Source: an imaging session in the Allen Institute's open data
# Somatostatin cells that fall silent when there is something to see

Somatostatin interneurons in visual cortex have a reputation for answering large, strong patterns. In this mouse, most of the clearly responsive cells did just that. But scattered among them, in the upper part of the cortex, were cells that did the reverse. They were intensely active in front of a plain grey screen and shut down within a fraction of a second when a strong pattern appeared. Stripes of only 5% contrast were enough to halve their typical activity. A dozen cells, some of them from this same group, responded more to faint stripes than to strong ones, provided they moved in the right direction.

The activity on grey was also not a fixed resting level. Most of these cells were silent when the session began and came on over the first few minutes of viewing.

## The circuit and the experiment

Somatostatin (SST) cells are one of the main classes of cortical inhibitory neuron. Many collect excitation from nearby pyramidal cells and inhibit pyramidal dendrites in return. They also inhibit other interneurons, though rarely each other (Pfeffer et al., 2013), and they are inhibited by interneurons that make vasoactive intestinal peptide (VIP). In an earlier study with similar gratings, VIP cells responded to faint patterns, while SST cells responded only to strong ones and were rarely suppressed (Millman et al., 2020). Those SST cells were in layer 4, 275 µm deep. This recording also reaches the ones above.

The subject was a five-month-old male mouse carrying the calcium indicator GCaMP6f in SST-lineage cells. A two-photon microscope followed eight planes of primary visual cortex, each 400 µm across and 55 to 293 µm deep, about 11 times a second for an hour. The planes held 161 distinct cells, counting once any cell seen at two depths. Activity is given as ΔF/F, the percentage rise in fluorescence over baseline, which is an indirect measure of firing. The focus crept during the hour, halving or doubling the brightness of many cells, so early and late response sizes are hard to compare.

The mouse had no task. It watched 1,092 drifting gratings in eight directions, each lasting two seconds and followed by one second of grey. On another 28 blank trials the screen stayed grey. The first and third blocks varied contrast from 5% to 80% at a drift rate of 1 Hz, and the second and fourth varied drift rate from 1 to 15 Hz at 80% contrast. Six minutes of grey divided the session in half. The mouse ran on its wheel for 84% of the time, typically at 35 cm/s, so this is mostly a portrait of a running animal's cortex.

## Two groups take turns, and one lies near the surface

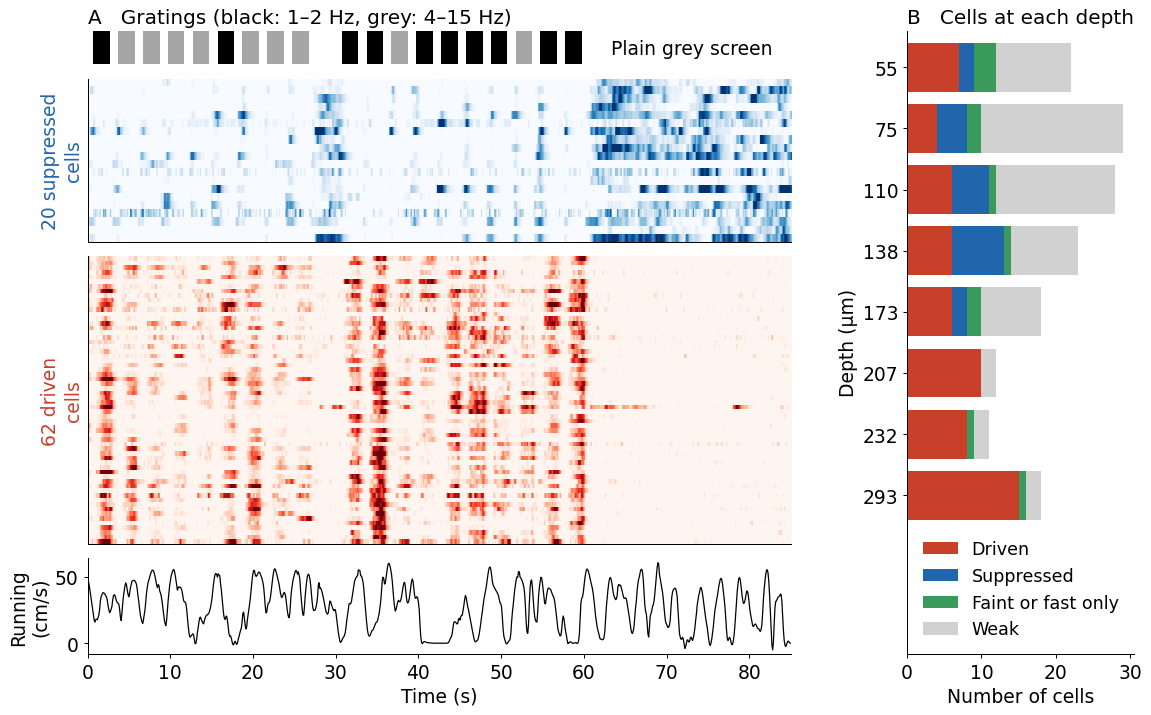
Strong, slow gratings (80%, 1 Hz) raised the activity of 62 cells, or 39%, by at least 10% ΔF/F over blank trials. These driven cells gained a median of 27% ΔF/F, averaged over directions, and were almost silent on grey. The same gratings lowered the activity of 20 cells, or 12%, by at least as much. These suppressed cells fell from a median of 67% ΔF/F on blank trials to 4%. Panel A shows the alternation. A single blank trial, just before the 30-second mark, released the suppressed cells, and the end of the block released them for minutes.

Eleven other cells were excited selectively by faint or fast gratings. The remaining 68, nearly all superficial, were only weakly modulated, at a level hard to separate from the glow of surrounding axons and dendrites. That background cannot explain the two main groups. Suppression was present in uncorrected fluorescence, and excitation survived removing the whole background signal. The division was also stable: virtually every cell with a clear effect in the first half of the session kept its sign in the second.

Depth mattered (panel B). Between 55 and 173 µm, 29 of 120 cells were driven and 20 were suppressed. From 207 µm down, 33 of 41 were driven and none was suppressed. The boundary is not absolute, since one bright cell at 207 µm, too poorly outlined to be counted, was also suppressed.

The deep cells therefore match the published picture from layer 4, and the surprise is largely confined to the upper layers. Genetic subtypes of SST cell are known to lie at different depths, so the suppressed cells could be one of them. Against this, a study that identified subtypes directly found that they differed in their dependence on brain state, but not significantly in their visual responses (Bugeon et al., 2022). A difference in local input is just as plausible.

## Suppression is more sensitive than excitation

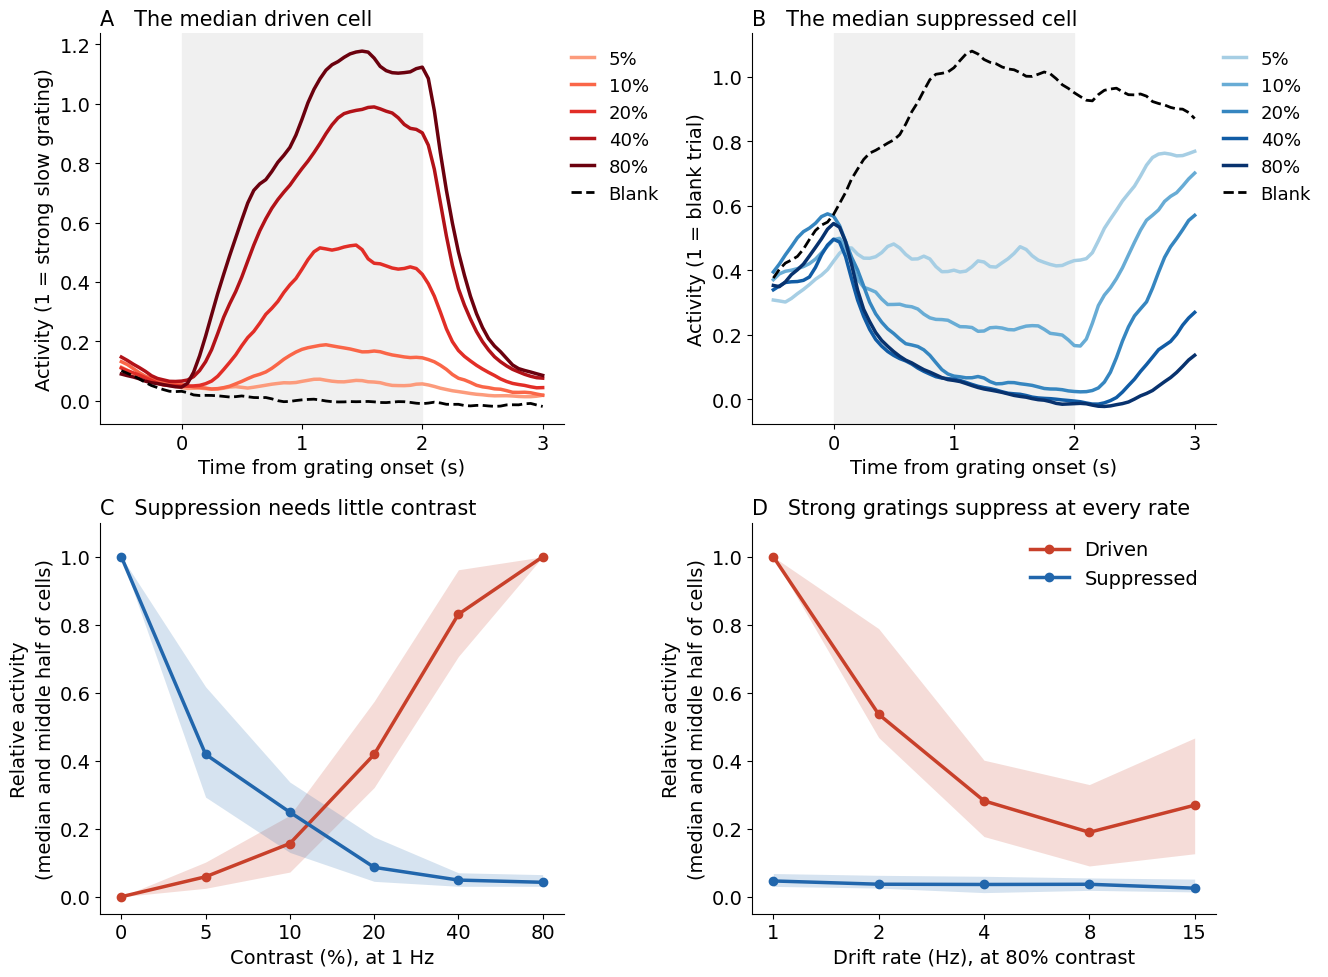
The two groups were not mirror images. A 5% grating held the median suppressed cell at 42% of its blank level, mainly by halting its recovery from the previous grating, while the median driven cell reached only 6% of its full response. At 10% contrast the figures were 25% and 16%. Driven cells needed about 24% contrast for half their response, whereas 12 of the 20 suppressed cells were at least half suppressed by the faintest grating shown (panels A to C).

Drift rate separated them further (panel D). Of the 62 driven cells, 55 preferred the slowest rate. Their response fell to 55% at 2 Hz and 20% at 8 Hz, recovering slightly to 29% at 15 Hz. Suppression was nearly complete at every rate, leaving 3% to 5% of blank activity, although gratings this strong would hide any preference.

Suppression could also come first. It began within about 0.1 s and halved the signal by 0.3 s, for slow and fast strong gratings alike. Driven cells started almost as promptly for strong slow gratings, but took about 0.25 to 0.3 s for fast gratings or those of 20% contrast. A calcium indicator under-reports weak firing, so it may exaggerate both this lag and the gap in sensitivity.

The driven cells are therefore unlikely to be the main source of suppression, but they may contribute. At 5% contrast, an unusually large response in the driven group did not predict deeper suppression. At 10% and 20% it did, modestly (correlations of about −0.2), as either direct inhibition or a shared input would produce.

At low contrast, suppression also depended on direction. Gratings of 5–10% moving roughly front-to-back left a median of 24% of blank activity, against 37% for the opposite directions, and 18 of the 20 cells leaned this way. Faint front-to-back motion is just what VIP cells prefer (Millman et al., 2020), which makes them a candidate, though the driven cells share that bias. VIP cells are a poor candidate at high contrast, where they are themselves known to be suppressed. One guess there is inhibition from fast-spiking parvalbumin cells, which one study found to contact superficial SST cells in this area (Walker et al., 2016). Another is that gratings withdraw an excitatory input that is active on grey.

One consequence of such sensitive suppression is that the average signal of all 161 cells was lower for a faint grating than for nothing at all: 13% ΔF/F on blanks, 8% at 10% contrast and 16% at 80%. A dip in inhibition could help faint patterns get through. But the dip depended on the large signals of a few cells, and shrank or vanished when all cells were put on an equal scale. It may not reflect the inhibition that pyramidal cells receive.

## A dozen cells prefer faint stripes

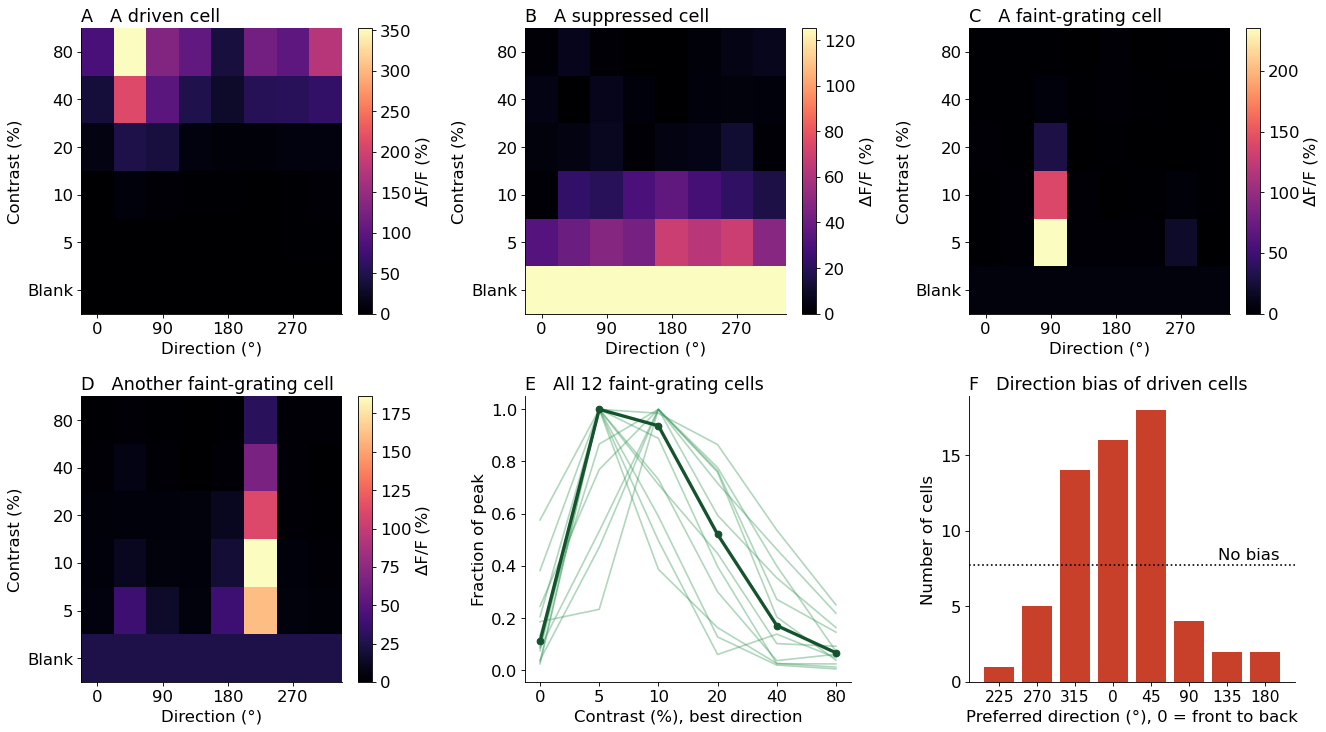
A typical driven cell responded more as contrast rose (panel A), and a purely suppressed cell lost activity in every direction (panel B). Twelve cells did something else (panels C to E). For a particular direction, they responded more to gratings of 5–10% contrast than to either a blank or the 80% grating, even on trials that played no part in choosing that direction. Seven of them exceeded 100% ΔF/F, placing them among the most responsive cells in the recording. Raising the contrast to 80% cut the response to a median of 8% of its size, although one cell responded fully again when the strong grating drifted at 8 Hz.

These cells were sharply tuned. Faint motion at right angles to the preferred direction evoked a median of about 15% of the best response, compared with 42% for driven cells at high contrast. Eleven kept the same preferred direction in both halves of the session, and the twelfth responded about equally to two opposite directions. Ten lay at 173 µm or above.

Four of the twelve also belonged to the suppressed group, which suggests that the two behaviours share a mechanism. A cell with sensitive, tuned excitation and broad inhibition that grows with contrast would respond only in a narrow window of faint stimuli. With enough background drive, the same cell would also be active on grey. The tuned input could come from layer 2/3 pyramidal cells, many of which prefer low contrast (Millman et al., 2020). These cells did not simply copy VIP cells, which nearly all prefer front-to-back motion, because their preferred directions were scattered.

Faint stimuli were not their exclusive property. Thirty-five driven cells had small but reliable responses at 5% contrast. The driven group as a whole identified the direction of such a grating on half of held-out trials, against one in eight by chance.

## Driven cells favour front-to-back motion

All 62 driven cells were tuned for direction, mostly broadly, and their preferences were lopsided (panel F above). Forty-eight preferred motion within 45° of front-to-back, where about 23 would be expected without a bias. Only five preferred the three opposite directions. Whatever their peak, 59 of the 62 responded more to the front-to-back directions than to the opposite ones, by a median factor of 1.5.

The bias appeared in all four blocks, but faded with drift rate, to a factor of 1.2 at 8 Hz and none at 15 Hz. It did not come from the mouse's running, which averaged 22 cm/s for both sets of directions. It differs from the varied preferences reported for layer 4 SST cells (Millman et al., 2020).

Front-to-back is the way the world slides past a running mouse, so these cells could supply extra inhibition against the slower part of the motion that the animal causes itself. That is a guess. They may simply inherit a bias from the pyramidal cells in this one patch of the visual map.

## Activity on grey builds up early and depends on recent gratings

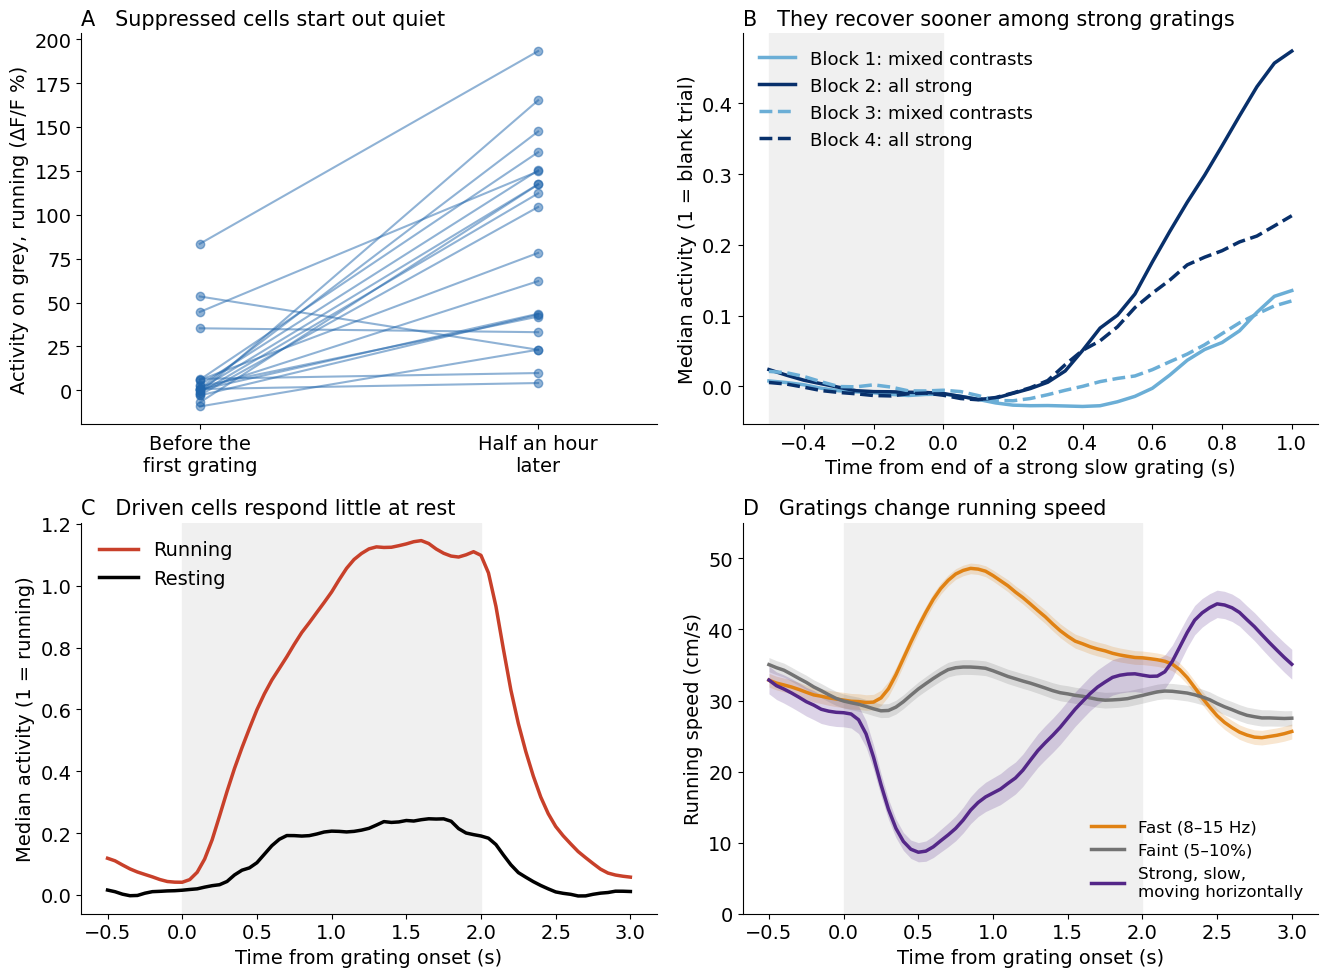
In the 20 seconds of grey before the first grating, the median suppressed cell sat at 1% ΔF/F, and 16 of the 20 were essentially silent. Half an hour later, on grey and at almost the same running speed, the median was 87% (panel A). Most of the rise came early. In the gaps after weak gratings, the group reached 9% of its usual blank-trial level in the first minute, 41% in the second and 76% after the fifth. Driven cells also grew over this period, but they started at about two-thirds of their later response.

Once established, the activity was more than a brief rebound, since it lasted through all six minutes of grey. It did depend on what had just been shown. In the mixed-contrast blocks, half a second to a second after a 20% grating ended, the median cell was back to 45% of its blank level. After an 80% grating it had reached only 6%, although both gratings had nearly silenced it.

This after-effect depended in turn on the surrounding trials (panel B). After the same strong, slow grating, the median cell recovered to 4% and 7% in the two blocks of mixed contrasts, but to 30% and 16% in the two where every grating was strong. Sixteen of the 20 cells recovered further in the all-strong blocks, at similar running speeds. There was no steady trend over the hour.

A plausible explanation is that a run of strong gratings wears down the pathway that suppresses these cells, letting them escape sooner, and that it recovers when the stimulation eases. The quiet start is harder to interpret, because the opening grey period was brief. Adaptation to the gratings or the light, a change in arousal, or warming by the imaging laser could each have brought the cells on. In any case, what looks like spontaneous activity in these cells depends on when it is measured.

## Both groups are stronger during running

During long rests, the driven cells' response to strong gratings fell to a median of 23% of its size during running (panel C). All 62 cells responded less, across 36 trials from nine separate rests. Suppressed cells were also quieter, and gratings still silenced them. During the one long pause on grey, 18 of 20 were less active, at a median of 45% of their running level. Stronger SST responses during running are well known (Pakan et al., 2016; Dipoppa et al., 2018). Here, running went with more activity in whichever group the screen favoured.

The gratings in turn changed the running (panel D). Strong, slow gratings moving horizontally made the mouse brake from 30 to 12 cm/s within the first second. Fast gratings made it speed up from 31 to 43 cm/s. These reactions did not create the two groups. Suppression was as deep when the mouse accelerated as when it braked, and all 82 cells kept their sign on trials with uninterrupted running.

Brief slowdowns were also different from rests. When the mouse nearly stopped for a single grating, driven cells kept 77% of their response. Their gain therefore seems to follow a slow state of arousal more than the movement of the legs. A neuromodulator such as acetylcholine is a possible carrier, though none was measured, and drowsy eyes could also weaken responses at rest.

## Driven cells fluctuate together, suppressed cells mostly alone

Across repeats of the same strong grating, driven cells rose and fell together, with a median pairwise correlation of 0.24 after allowing for running. The correlation declined only gently with distance, from 0.28 within 100 µm to 0.21 beyond 300 µm. It fell from 0.27 within a plane to 0.18 across 150 µm or more of depth. Cells with similar tuning shared more. This fits cells that sample a wide, overlapping pool of pyramidal neurons. A trace of the same structure remained while the mouse ran in front of grey: correlations were only 0.09, but the same pairs tended to be the more strongly coupled (r = 0.27).

Suppressed cells were switched off together by every strong grating, yet they were nearly independent when active. Their median correlation on grey during running was 0.02, at any distance, despite their large signals. It rose to about 0.1 when the mouse stopped. They appear to share an off-switch, and may draw their bursts from private inputs or their own membrane properties.

The groups could also trade places with no grating present. Seven times on grey, 15 to 34 driven cells burst together, and the suppressed group dropped on average to about a quarter of its resting level. All seven bursts came during or at the end of one two-minute pause in running. They may be internally generated. But the wheel was jiggling as it might during grooming, and a paw or a blink crossing the eye would itself be a visual stimulus.

## What this adds, and what remains open

In this mouse, cells of the SST lineage covered the whole contrast range by dividing it up. Some were active with no pattern, some with faint patterns of a particular direction, and a larger group with strong, slow ones. If they contact different targets, a change in contrast would shift where inhibition lands as well as how much there is.

The main uncertainty is identity. The genetic label marks any cell that once expressed somatostatin, and it is known to include some parvalbumin cells, about 3% of labelled cells in layer 2/3 of this area (Hu et al., 2013). That is too few to account for the suppressed group, but the unusual cells could still belong to another class. Even when silent, suppressed cells stood out from the background more than twice as brightly as driven cells, so an effect of heavy indicator expression is also possible. Reading out the genes of these same cells, and finding them in other mice, would show whether they are a true type of somatostatin neuron.

